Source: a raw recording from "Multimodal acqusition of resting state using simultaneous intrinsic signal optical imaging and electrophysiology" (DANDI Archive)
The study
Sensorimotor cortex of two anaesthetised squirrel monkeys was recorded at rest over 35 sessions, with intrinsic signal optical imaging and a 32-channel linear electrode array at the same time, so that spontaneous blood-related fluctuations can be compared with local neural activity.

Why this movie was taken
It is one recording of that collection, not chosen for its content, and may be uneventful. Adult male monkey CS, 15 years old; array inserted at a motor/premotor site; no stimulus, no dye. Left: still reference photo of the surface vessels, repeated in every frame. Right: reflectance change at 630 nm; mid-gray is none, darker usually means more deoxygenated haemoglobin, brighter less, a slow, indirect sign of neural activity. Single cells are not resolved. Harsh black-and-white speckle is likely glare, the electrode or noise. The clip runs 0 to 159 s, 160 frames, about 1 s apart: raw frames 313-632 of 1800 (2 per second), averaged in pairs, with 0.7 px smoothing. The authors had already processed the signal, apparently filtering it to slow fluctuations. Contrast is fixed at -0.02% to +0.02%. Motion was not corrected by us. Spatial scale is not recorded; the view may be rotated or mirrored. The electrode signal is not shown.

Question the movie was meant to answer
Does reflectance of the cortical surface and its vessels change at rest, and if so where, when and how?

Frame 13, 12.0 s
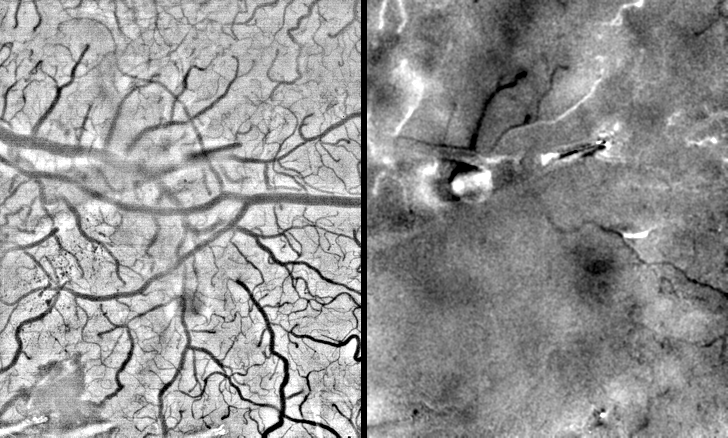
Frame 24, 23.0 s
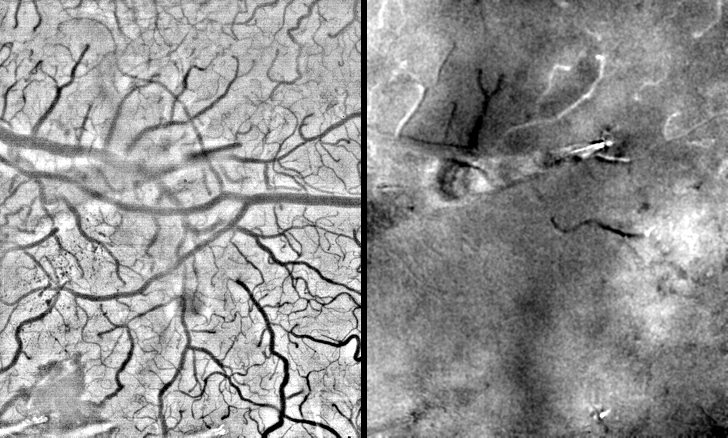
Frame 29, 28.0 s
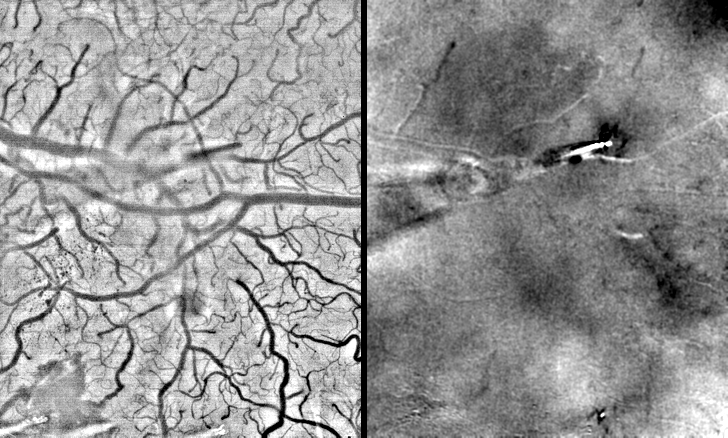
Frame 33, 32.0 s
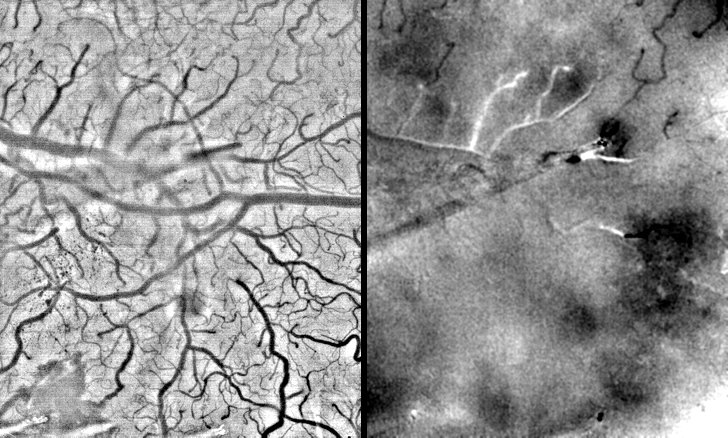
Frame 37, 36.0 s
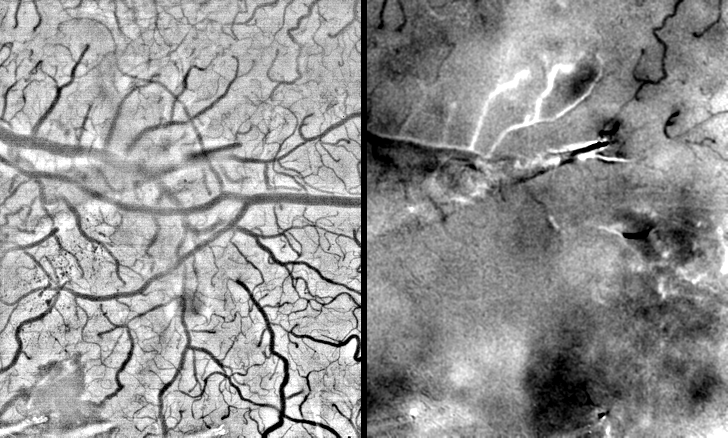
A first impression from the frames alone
Two adjacent veins are usually in opposite oxygenation states. Frames: the side vein is bright while the pale vein is dark at 9-23, 58-69, 104-109 and 149-154 s. The signs are swapped at 43-50, 76-77 and 122 s. Exceptions are 135-136 s (both bright) and 142-145 s (both dark in parts). The notes treat the veins as independent, but repeated opposition suggests a relation. Inference: the two drainage fields may compete for flow from a shared artery, or share one fluctuation with a delay near half a cycle. Main artefact alternative: subtracting a global mean during processing can create opposite signals.

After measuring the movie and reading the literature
Two vessels opposed once, together in another recording
Two neighbouring surface vessels in resting monkey cortex brighten and darken in opposition through one clip, but the same two places on the brain rise and fall together in another recording from the same animal, so the opposition is a passing state of the patches around them, seen after the image average was apparently removed, and not a fixed relation between the vessels.

Blood oxygenation and volume in resting cortex drift slowly, and surface vessels drift with the tissue near them. The first reader saw a side vein (S) and a paler neighbour (P), entering one trunk on the same side, usually in opposite states, and suspected a relation.

Tests that could not be run come first: flow, uncorrected reflectance, all 1800 frames, and proof that P is a vein. Any cause is therefore untested.

The observation is real in this clip. The correlation is -0.86, negative in all four quarters, with 93% of the clear frames opposed. The chance that any of 120 pairs is this low is 0.008 by randomised traces, although only about three cycles fit in the clip and the null does not include mean removal.

It is not a lasting relation. The same vessels appear in rec_16217855 from the same monkey. Registered there, the pair is in step: +0.59 to +0.63, positive in every quarter, opposed in about a quarter of frames. P is faint in that movie, so its trace is partly tissue. Of 17 other neighbouring pairs in three movies, none falls below -0.5 and the mean is +0.43. In the main movie P is just as opposed to two distant vessels (-0.91, -0.92), while other neighbours agree.

The best reading is that each vessel largely shares the state of its tissue (S 0.82, P 0.95) and that two adjoining patches were opposed during this clip. This is incomplete. Regressing out adjacent tissue brings the link to 0.04, but tissue farther away leaves -0.13 to -0.44. Other pairs keep strong partial correlations, so tissue does not account for vessel signals in general.

Could processing have produced it? In part. The frame mean barely moves (0.025 against 5.0), so a whole-image mean was almost certainly removed, which can create or inflate negative correlations (PMC4923135). Restoring an independent common signal of 0.01-0.02% would take r to zero or above. Whether absolute oxygenation was anti-phase cannot be told. Mean removal alone does not explain -0.64 after local subtraction. The excerpt of 320 frames also limits the count of cycles.

The nearest opened paper, PMC6099526, describes local slow-oscillation regions in human cortex, with small vessels belonging to one each. Pial veins draining local tissue changes is known (PMC7741035). What is left as new is one pair whose sign differs between two recordings. I score it low.

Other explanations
1. Mean removal turned a shared rise and fall into opposition: about 0.6 that absolute reflectance was not truly anti-phase (this can hold together with the best explanation). Adding an independent common signal of sd 10e-3 % gives r -0.02, and 20e-3 % gives +0.57. Against it as the sole cause: -0.64 after local subtraction, and most neighbours are positive.
2. Vessels competing for flow from a shared artery, about 0.06. For: the residual partial to -0.44 with far rings. Against: positive in rec_16217855; equal opposition with distant vessels. No flow data.
3. One signal with a half-cycle delay or a travelling wave, about 0.1. Strongest opposition is at zero lag; the +0.65 peak at 21 s is what any narrow-band signal near 0.02 Hz gives. A fixed delay is disfavoured by the sign change in rec_16217855.
4. Chance among few cycles, about 0.15. Against: surrogates, including family-wise 0.008. For: about three cycles, post hoc choice, and the reversed sign in the other movie.
5. Motion or glare, under 0.05: the signal fills broad tissue patches.
6. P is not a vein: unresolved. It is paler (minimum 87-99 against 28-35 for S), and lags along it are unstable between halves.

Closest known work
Nearest, PMC6099526 (passages opened): human cortex, slow haemodynamic oscillations in local regions, each with its own frequency and continuous phase; small vessels take part in only one. Same: vessels belong to local slow-oscillation regions. Differs: about 0.1 Hz, oxy/deoxy haemoglobin, no opposed neighbouring tributaries in the passages read.
PMC4923135 (passages opened): global signal removal forces mean seed correlation to zero or below and can create or inflate negative correlations. Differs: human fMRI.
PMC7741035 (passages opened): local haemodynamic changes drain into pial veins. Differs: stimulus-evoked.
PMC5167001, PMC10518810, PMC8920489: listed by search, not opened.
Left as new: only a description of one pair in squirrel monkey at about 0.02 Hz that is opposed in one recording and in step in another.

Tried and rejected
- Earlier claim that no vessel-specific opposition remains: narrowed, because farther flank rings leave partials to -0.44.
- Earlier statement that the same pair could not be tested: wrong; it was registered in rec_16217855. In a check the main-movie 'opp 0.00' figure is invalid because those values were not zero-centred; correlations are unaffected.
- Blood streaming: P's signal follows the trunk's upper wall to the mouth of S (r 0.93 to 0.54), but the trunk leads P slightly, so flow direction stayed open.
- Lags along P as an artery/vein test: unstable between halves, although a known 2 s delay was recovered.
- A single dominant mode: r = -0.56 remains after removing PC1.
- Fixed spatial high-pass making all neighbours negative: rejected; mean correlation against distance dips only to about -0.1.

